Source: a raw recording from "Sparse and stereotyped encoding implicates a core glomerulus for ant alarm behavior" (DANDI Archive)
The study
The authors image odour-evoked calcium in the antennal lobe, the brain's first smell centre, of living clonal raider ants (Ooceraea biroi). They ask how alarm pheromones and general odorants are represented across glomeruli, and how alike this is between individuals.

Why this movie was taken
It is one of many recordings, each with one odour or paraffin oil (negative control); this ant belongs to the general odorant set. A 55-day-old worker received 48% isopropanol from 2.3 to 7.3 s. Transgenic GCaMP6s (ObirOrco-QF2, 15xQUAS-GCaMP6s) in olfactory sensory neuron axons brightens as calcium rises. Right antennal lobe, two-photon; up is lateral, right is anterior, though the picture may be rotated or mirrored. Left: fluorescence, dim planes brightened. Right: largest rise over the first two volumes, black 0% or less to white +150%; falls are not shown, and movement or depth drift can cause speckle, patches or bright edges. Each frame is a maximum projection of 8 of 33 planes (35-140 µm deep, 15 µm apart), so depth is lost and activity between the chosen planes may be missed. 40 frames, about 1.2 s apart, 0 to 47.18 s; 0.385 µm per pixel. Sideways movement was corrected; bleaching was not. The recording was not chosen for its content and may be uneventful.

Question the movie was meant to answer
Does calcium in the antennal lobe change around the isopropanol stimulus, and if so where, when and for how long?

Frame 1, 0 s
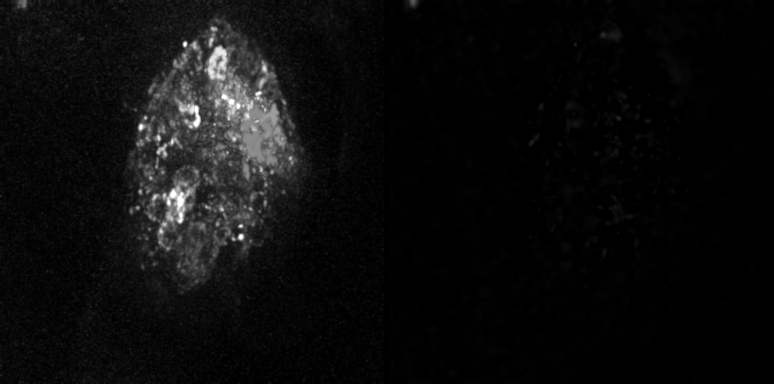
The antennal lobe is resting before the odour arrives, with its sensory axons visible through the basal fluorescence of GCaMP6s. These axons belong to Orco-expressing olfactory sensory neurons in the antenna. In insects generally, neurons sharing a receptor converge on the same glomerulus, where they synapse with projection neurons and local interneurons. Odour binding opens receptor-Orco channels, spikes travel to the axon terminals and calcium enters there, so GCaMP6s should report which input channels isopropanol recruits; second-order neurons are unlabelled.

The axons fill a tapering lobe, some outlining rounded or ring-shaped territories that are probably glomerular rims. Bright loops and puncta sit among dimmer neuropil, but this unevenness may reflect axon density, reporter level or resting calcium, so brightness alone does not identify active glomeruli. One broad patch along the lobe's flank is uniformly bright, probably clipped, so a rise there could be hidden in the fluorescence view.

The change map is almost black, with only faint specks. Since this volume helps define the baseline, that near-zero change is largely expected, and cannot by itself exclude spontaneous firing. Isopropanol starts at 2.3 s; a receptor-driven response should fill compact, glomerulus-sized areas, whereas movement would produce scattered specks or edges.

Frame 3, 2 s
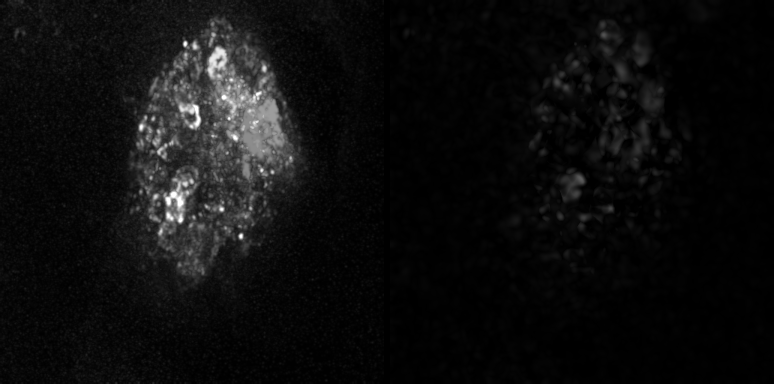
The lobe shows its first change as isopropanol begins, but this frame does not yet establish an odour response. A weak rise is scattered through much of the neuropil, with one compact, roughly glomerulus-sized patch beside the bright axon loops away from the tapered tip, and softer patches along the flank and near the tip. The compact patch could be calcium entering terminals of one receptor class. The timing allows it only barely, since the odour opened around the start of this volume and must still reach the antenna.

Movement probably contributes much of the rest. Several bright axon puncta fade or change outline, and the end opposite the taper looks altered and slightly retracted, as if the tissue shifted in depth. Calcium alone should not rearrange axons. This is also the first volume outside the baseline pair, so such a shift would now show. True activation should grow and hold its shape in the same territories during the odour.

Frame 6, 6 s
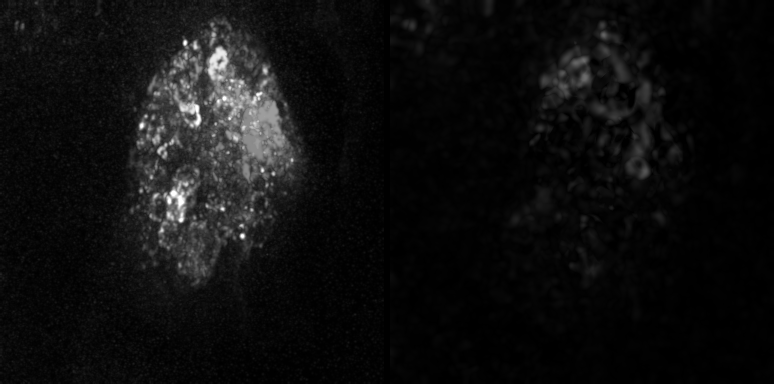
Some sensory terminals near the lobe's tapered end may be starting to respond, because calcium appears to build there while isopropanol is still on. A faint rise on the flank opposite the uniformly bright patch widens after 4 s into a compact cluster, perhaps a few neighbouring glomeruli, and is strongest now. Such a build-up over successive volumes fits odour reaching the antenna and GCaMP6s integrating spikes, though the rise is still modest. A small ring below the bright patch appears only in this volume. It could be terminals around a glomerular rim, but needs to persist.

The earlier compact patch beside the axon loops instead held to 4 s, faded and is now gone, despite continuing odour. That weakens it as a sustained isopropanol response; a brief or spontaneous transient or a depth shift is likelier. Drift is a weaker rival for the new cluster, because the axon outlines hardly change from 4 to 6 s while the cluster's own fluorescence climbs by roughly a sixth, although small patches outside the lobe also brightened.

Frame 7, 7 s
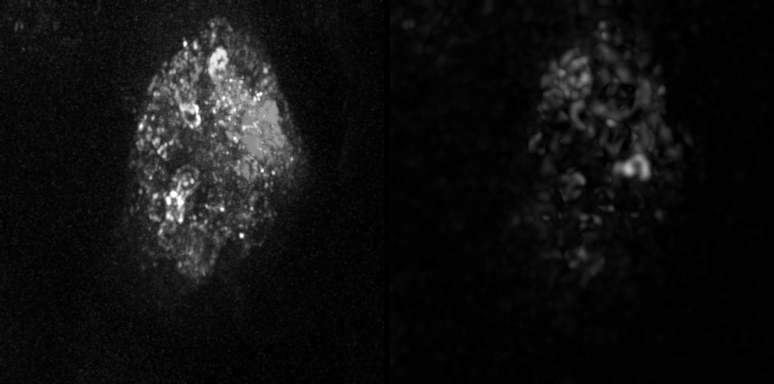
Sensory terminals just below the uniformly bright patch are now the strongest candidate response to isopropanol, at about the end of the odour pulse. The ring seen at 6 s holds its place and brightens sharply into an arch with an adjoining spot, spanning roughly one or two glomeruli. Its persistence answers the earlier doubt that it was a one-volume flicker, and calcium building in one receptor channel's axons would explain the gain. The hollow centre may reflect terminals concentrated at a glomerular rim, or a core too bright for its rise to register.

The cluster on the opposite flank also keeps building. It shows finer spots, but its overall gain grows by about a third since 6 s, its fourth successive increase, which strengthens it as a second responding group of glomeruli.

Depth drift remains a rival, because the ring's lower edge disappears as it brightens and curved fragments and specks appear across the lobe. The axon loops alter only slightly in this volume, however, so a shift large enough to create the arch by itself seems less likely.

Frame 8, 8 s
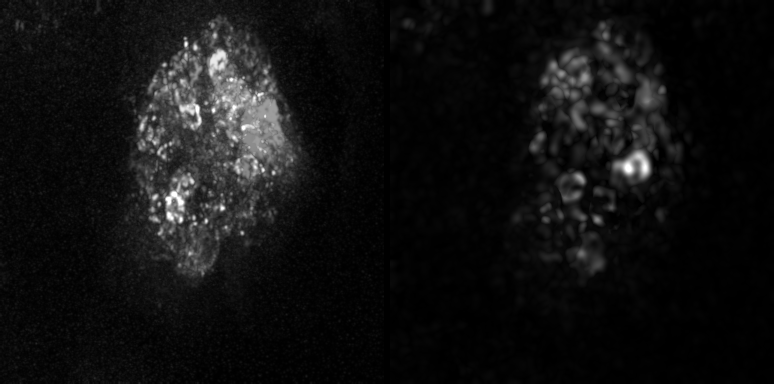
The sensory terminals below the uniformly bright patch are still gaining signal about a second after isopropanol stopped. Their arch now closes into a nearly complete ring with a spot on its inner side at the top of the scale, together about 13 by 10 µm, and a rounded territory stands out there in the fluorescence too. The faint return of the lower edge weakens my use of its loss at 7 s as evidence for drift. Calcium still rising in one or two glomeruli would fit, with lingering odour vapour and slow GCaMP6s kinetics probably carrying it past odour offset. The opposite-flank cluster levels off at its highest value so far, having gained most of it before this volume.

A fainter ring strengthens beside the bright axon loops, near the early transient patch, and an angular outline appears between the two rings. These could be weaker glomerular channels. However, the axon loops are clearly reshaped now and patchy gain spreads across the lobe, so tissue moving in depth could also bring glomerular rims into view. A calcium response should now decay, whereas a depth shift could persist.

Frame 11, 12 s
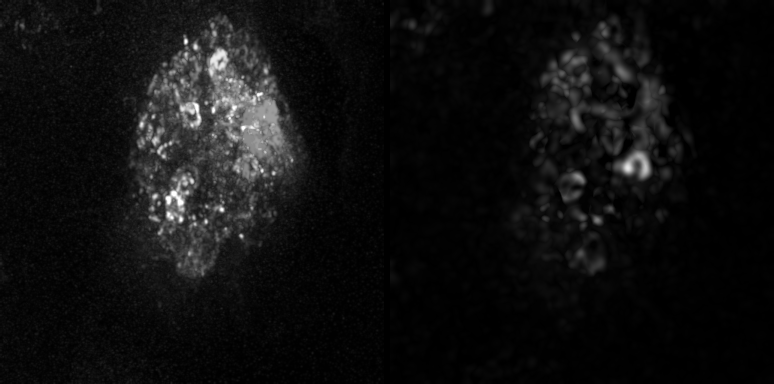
The sensory terminals below the uniformly bright patch are probably clearing calcium now that isopropanol has been off for about five seconds. Their ring peaked near 8 s and has since dimmed by about a fifth without moving, its lower edge opening first and its inner spot staying strongest. The rounded territory there is also less distinct in the fluorescence. Rising during the odour and decaying afterwards in one or two glomeruli is what receptor-driven input predicts, so this strengthens that reading over a lasting depth shift. The decline is slow, perhaps because GCaMP6s releases calcium slowly and residual odour keeps some neurons firing.

The opposite-flank cluster fades faster, losing about a third of its gain since 8 s. It began earlier than the ring and is clearing earlier too, while the axon outlines stay in their new position, so it also behaves like odour-driven calcium. The ring beside the axon loops instead dims near 10 s and then returns, and the angular outline I suggested might be a weaker channel broke up within one volume, leaving mainly a bright lower corner; both now look more like tissue motion. Faint curved bands nearer the tapered tip persist with little decay, which also suits displacement.

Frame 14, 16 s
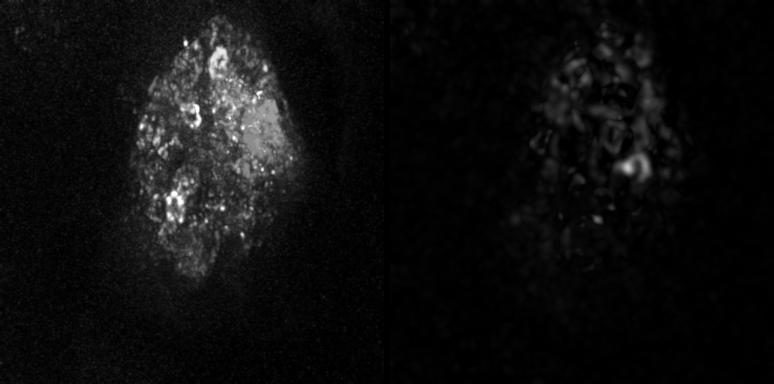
The sensory terminals below the uniformly bright patch are still holding raised calcium more than eight seconds after isopropanol ended. Their arch and inner spot stay in place; since 12 s the arch has lost roughly a third of its gain and the spot about a sixth. My earlier appeal to slow GCaMP6s now looks insufficient, because in other neurons the indicator usually decays within a few seconds. Lingering odour on the antenna or prolonged receptor firing probably contributes, though a lasting depth offset could add to the signal.

The ring beside the axon loops behaves differently. It brightens to 15 s, then almost vanishes by 16 s, together with much of the angular outline next to it and the nearby patchy gain. Such an abrupt, shared loss, with no odour change, suits tissue slipping back toward its baseline depth better than several glomeruli clearing calcium at once. That the arch survives this shift strengthens the case that it reports real calcium. The opposite-flank cluster is down to about half its 8 s gain after a gradual decline, not a sudden one, which again fits clearing calcium; the weak bands near the tapered end persist, faded, and remain ambiguous.

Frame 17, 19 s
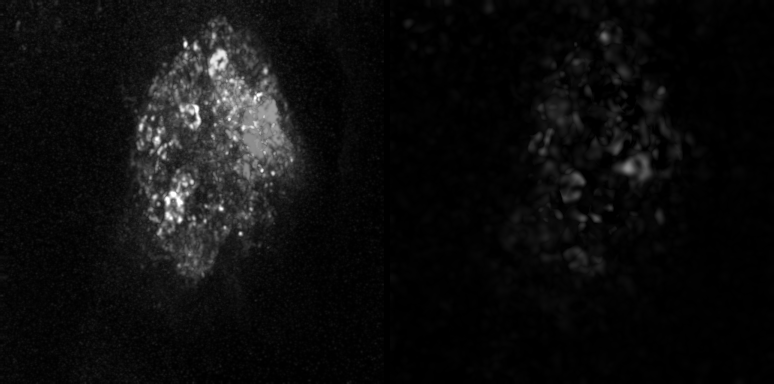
The sensory terminals below the uniformly bright patch are now losing calcium more clearly, about twelve seconds after isopropanol ended. Their inner spot has fallen to about half its peak, in place, and the signal has not returned to baseline. Such a long tail still suggests prolonged input, perhaps from residual odour or slowly deactivating receptors. Some of the fall could also come from tissue shifting in depth, since the ring's hollow centre partly fills at 18 s and reopens at 19 s.

The opposite-flank cluster has dropped close to background by 17 s and stays there, before the next visible change in tissue position. Its shorter response suggests that neighbouring receptor channels clear isopropanol activity at different rates.

The ring beside the bright axon loops, almost gone at 16 s, returns within one volume at 18 s and remains at 19 s. Coming and going with no odour change, it is unlikely to be an isopropanol-driven channel. Depth movement probably explains it better, although spontaneous firing in that one glomerulus remains possible.

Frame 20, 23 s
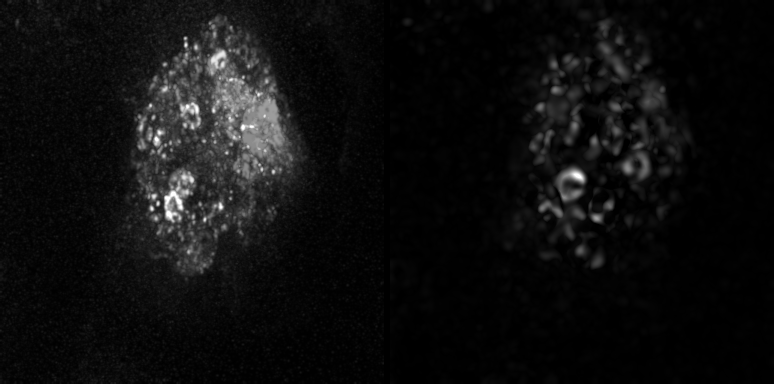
The lobe is probably shifting in depth again rather than responding anew, about 15 s after isopropanol ended. The ring beside the bright axon loops stays faint to 21 s, then brightens abruptly over two volumes, its upper edge reaching the top of the scale. The angular outline next to it returns at the same time, as in their shared appearance before 16 s, while patchy gain spreads through the lobe. The axon loops also separate into clearer rounded outlines, and the loop near the tapered tip looks smaller and dimmer. Calcium should not rearrange axons, although a spontaneous burst in one glomerulus could add to the ring.

The terminals below the uniformly bright patch do not join this surge; their ring and inner spot hold almost level in place, either because calcium there is clearing very slowly or because the shift offsets its decline. Still, a probable depth shift can evidently produce a compact, strong ring, so shape and brightness alone support that odour response less than I implied; its timing is better evidence. The opposite-flank cluster also stays low through the surge.

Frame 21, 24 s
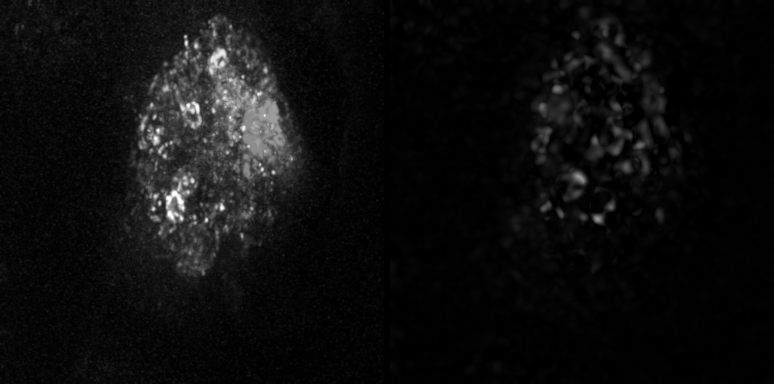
The lobe is probably slipping partway back in depth about 17 s after isopropanol ended, so the surge at 23 s looks more like displacement than a new response. The ring beside the bright axon loops loses roughly half its gain within one volume, keeping mainly its upper arc, and the patches at the end opposite the taper nearly vanish. The slip is incomplete, because the axon loops keep their separate rounded outlines and the lobe still resembles its displaced state more than its resting one. GCaMP6s could just about fall that fast after a brief burst, so firing in that glomerulus is not excluded. The angular outline persists with a bright lower corner, so it does not simply follow the ring.

The terminals below the uniformly bright patch also drop abruptly this time, leaving an inner spot and a broken outer arc. Calcium may still be clearing there, but the sudden shared loss shows that depth affects this territory too, so I leaned too heavily on its independence from motion at 16 and 23 s. Its late tail is now a poor measure of response duration; the rise and early decay remain the better evidence.

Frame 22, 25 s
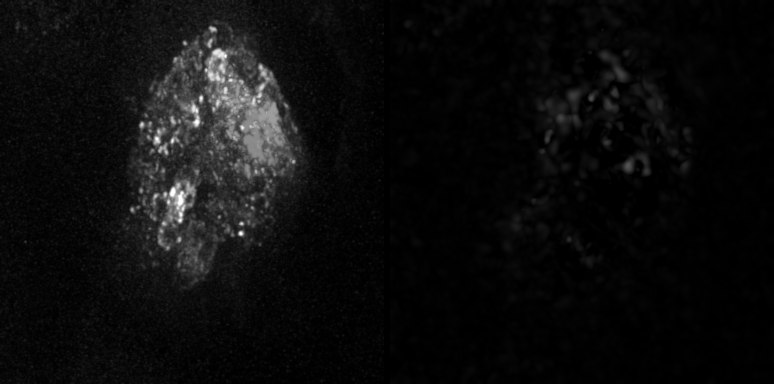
The lobe probably moves again in depth about 18 s after isopropanol ended, this time more completely. The ring beside the bright axon loops and the angular outline both vanish within one volume. Meanwhile the axon loops merge into a clump with a new loop beside it, and the end opposite the taper reaches further out. Calcium clearance would not remodel axons, so these two rings now look mainly like displacement. That end seemed to retract at 2 s, so the tissue may be returning toward its baseline depth, although black areas could also hide falls below baseline.

The terminals below the uniformly bright patch keep a weak inner spot and an arch whose top rejoins, in the same place. Their survival through a shift that removed the other rings modestly favours residual calcium there, so I may have discounted the late tail too strongly at 24 s. The changing outline still prevents a reliable estimate of its duration.

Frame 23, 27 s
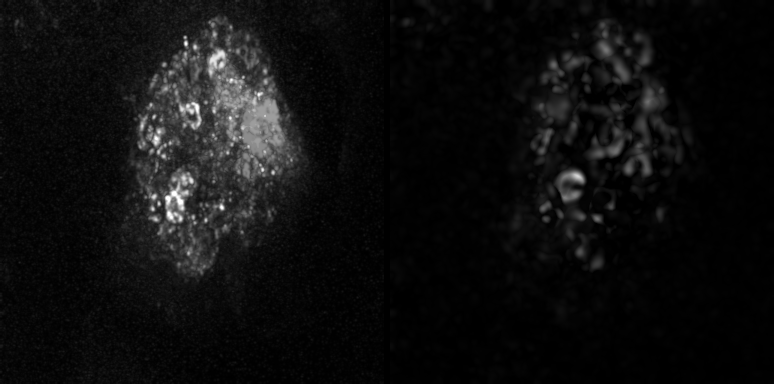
The lobe has probably swung back to the displaced depth it held at 23 s, nearly 20 s after isopropanol ended, rather than receiving new odour input. The ring beside the bright axon loops returns within one volume and is again the strongest signal, with part of the angular outline and patchy gain across the lobe. At the same time the clumped axon loops separate into distinct rounded outlines, another ring appears mid-lobe in the fluorescence, and the end opposite the taper pulls back. This repeated pairing suggests tissue alternating between similar positions, perhaps driven by muscle or gut movement in the head. A spontaneous burst could still add to the ring, but would not rearrange axons.

The terminals below the uniformly bright patch keep a weak arch in both positions, but it roughly doubles on returning to this one, so depth clearly contributes to its brightness. Compared with 23 s, when the tissue lay at nearly the same depth, their inner spot is about a third weaker and the arch has more even arms. That decline at matched position modestly favours residual calcium still clearing there.

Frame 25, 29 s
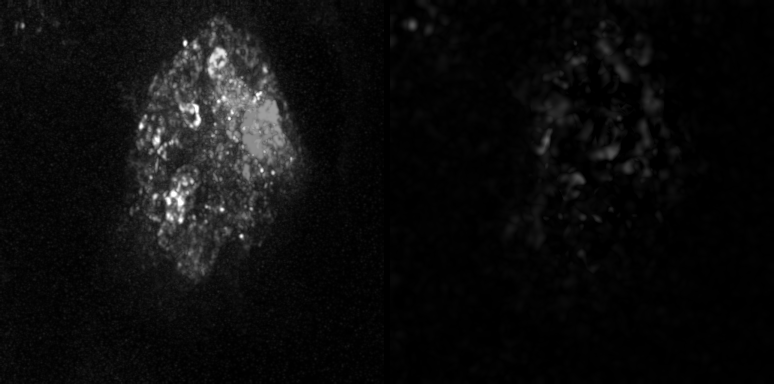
The lobe probably slips partway back toward its baseline depth about 22 s after isopropanol ended, with no sign of a new response. It first holds the displaced position, with the ring beside the bright axon loops still strong at 28 s. By 29 s that ring is reduced to a faint partial arc and patchy gain falls across the lobe together. The axon loops draw together and the end opposite the taper reaches slightly further out, but the arrangement matches that held from 2 to 6 s, not the fuller return at 25 s. The tissue therefore seems to have at least one intermediate resting position. Calcium clearance could dim terminals but would not remodel axons.

The terminals below the uniformly bright patch lose about half of their arch by 28 s, before this slip, and keep only a weak spot beside a faint ring. Residual calcium may be clearing there, although a smaller tilt could also change the outline. A mid-lobe band and an opposite-flank streak also survive the slip, so persistence across depth positions supports odour-driven calcium less than I suggested at 25 s.

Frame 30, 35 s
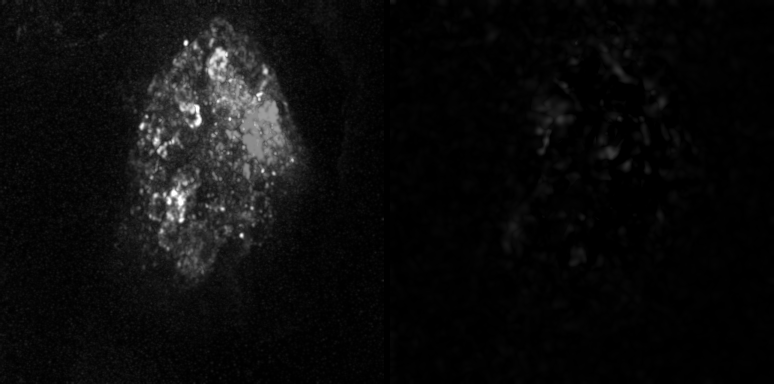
The lobe ends this interval close to its pre-odour state about 28 s after isopropanol stopped, with no sign of a new odour response. Smaller depth shifts probably still occur on the way. The ring beside the bright axon loops nearly disappears at 30 s, returns more weakly from 31 to 34 s with patches near the end opposite the taper, then goes with them within one volume at 35 s. The axon loops stay mostly clumped, so this excursion seems smaller than those at 23 and 27 s. With less remodelling to identify motion, brief spontaneous firing is harder to exclude, although the shared loss still favours movement.

The terminals below the uniformly bright patch keep only a faint spot beside a weak ring, which also fades by 35 s. Any odour-driven calcium there has probably largely cleared, but uncorrected bleaching could hide a small remainder. The mid-lobe band and opposite-flank streak dim too, so they look no more odour-specific.

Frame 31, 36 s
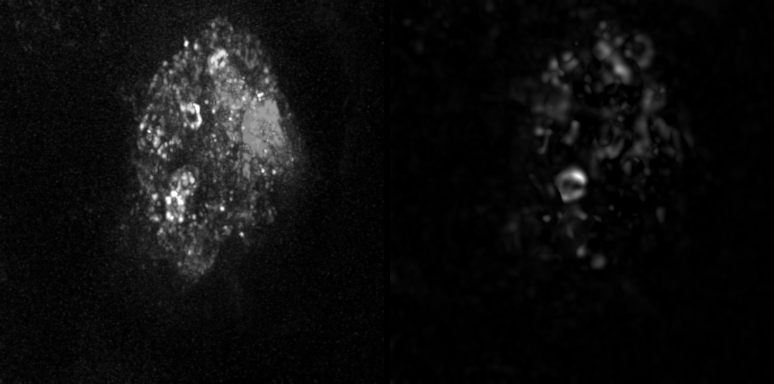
The lobe has probably jumped back to its displaced depth about 29 s after isopropanol ended, so this late surge is unlikely to be new odour input. The ring beside the bright axon loops returns from almost nothing within one volume, its upper edge strongest, while patchy gain spreads through the lobe and a fainter ring and elongated patches appear near the tapered tip. The clumped axon loops again separate into rounded outlines, and the loop near that tip looks smaller and dimmer, much as at 23 s. A spontaneous burst could brighten one glomerulus, but would not rearrange axons this widely.

The terminals below the uniformly bright patch gain only a faint partial arc among weak streaks, far from their strong ring at 8 s. The opposite-flank region likewise reaches only about a quarter of its 8 s gain. Displacement of this kind therefore does not by itself recreate either signal, which strengthens odour-driven calcium as the cause of both, although the two positions may not match exactly and bleaching could weaken the comparison.

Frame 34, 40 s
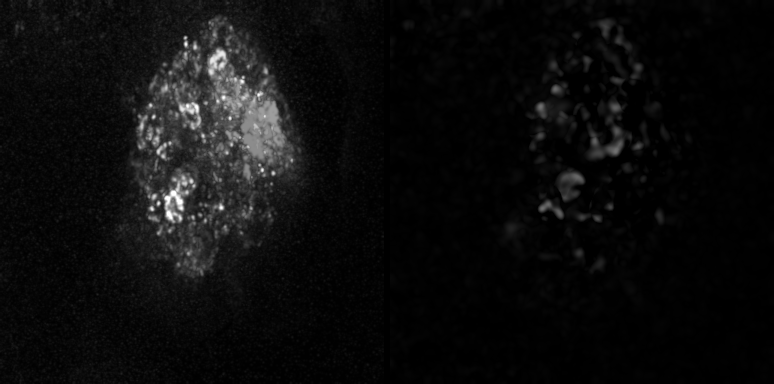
The lobe probably holds its displaced depth to 39 s, then slips partway back by 40 s, more than 32 s after isopropanol ended, with no sign of new odour input. The ring beside the bright axon loops stays strong and nearly the same shape to 39 s, which suits a held position better than a brief spontaneous burst. It then loses about half its gain within one volume, while patches near the tapered tip and along the flanks weaken and the loop near that tip brightens in the fluorescence.

The return looks incomplete, because the ring persists as a notched disc and the axon loops keep partly separate outlines. A mid-lobe patch and small spots beyond the ring survive the slip, so the tissue may be tilting rather than moving as one block; weak local firing cannot be excluded.

The terminals below the uniformly bright patch form no clear ring or arch at either position, so there is still no sign that their odour-period signal has returned.

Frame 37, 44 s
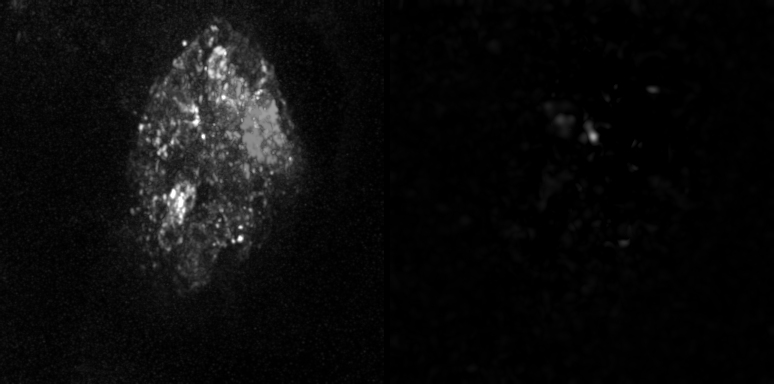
The lobe probably slips back toward its baseline depth by 44 s, about 36 s after isopropanol ended, with no sign of new odour input. The ring beside the bright axon loops weakens at 41 s, recovers at 42 s, then vanishes within one volume, while the axon loops merge into a clump with a faint loop beside it and the end opposite the taper reaches further out, as at 25 s. The mid-lobe patch dims, returns and collapses with the ring, so the local firing I left open for it at 40 s now looks less likely than displacement.

A small spot remains where one arm of that patch lay, possibly a bright axon punctum that has shifted. A faint, glomerulus-sized haze on the opposite flank stays in place through all these positions, so slight spontaneous calcium there is possible, but it is too weak and late to tie to isopropanol. The terminals below the uniformly bright patch still form no ring.

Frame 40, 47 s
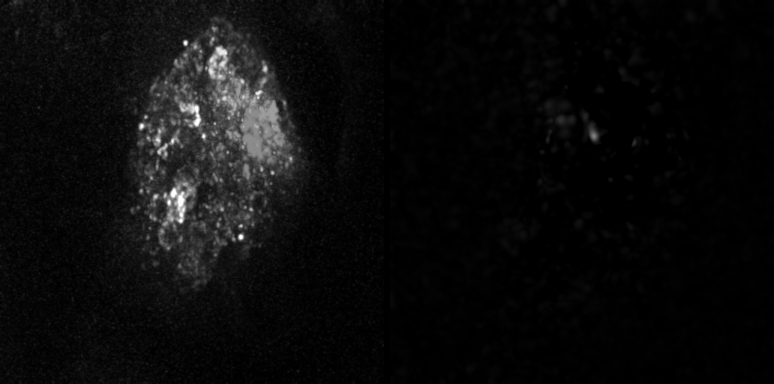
The lobe stays near its pre-odour state to the end, about 40 s after isopropanol stopped, with no new response. The axon loops remain clumped and the ring beside them stays absent, so the tissue probably holds close to its baseline depth. A hooked axon mid-lobe brightens by 45 s without a matching gain in the change map, which suits tissue settling back to baseline better than firing.

The small spot persists, slightly dimmer, at a bright punctum by the foot of that axon, supporting a displaced punctum. The faint haze beside it on the opposite flank also persists; weak resting calcium or a small remaining offset could explain it.

The terminals below the uniformly bright patch stay quiet, and so does the larger opposite-flank cluster. Two territories therefore remain plausible isopropanol responses: that cluster, building from about 5 s and gone by 17 s, and the stronger ring, appearing at 6 s and decaying more slowly from its 8 s peak. Together they probably cover several glomeruli. Motion makes the ring's duration uncertain, and this trial alone cannot confirm the cause.

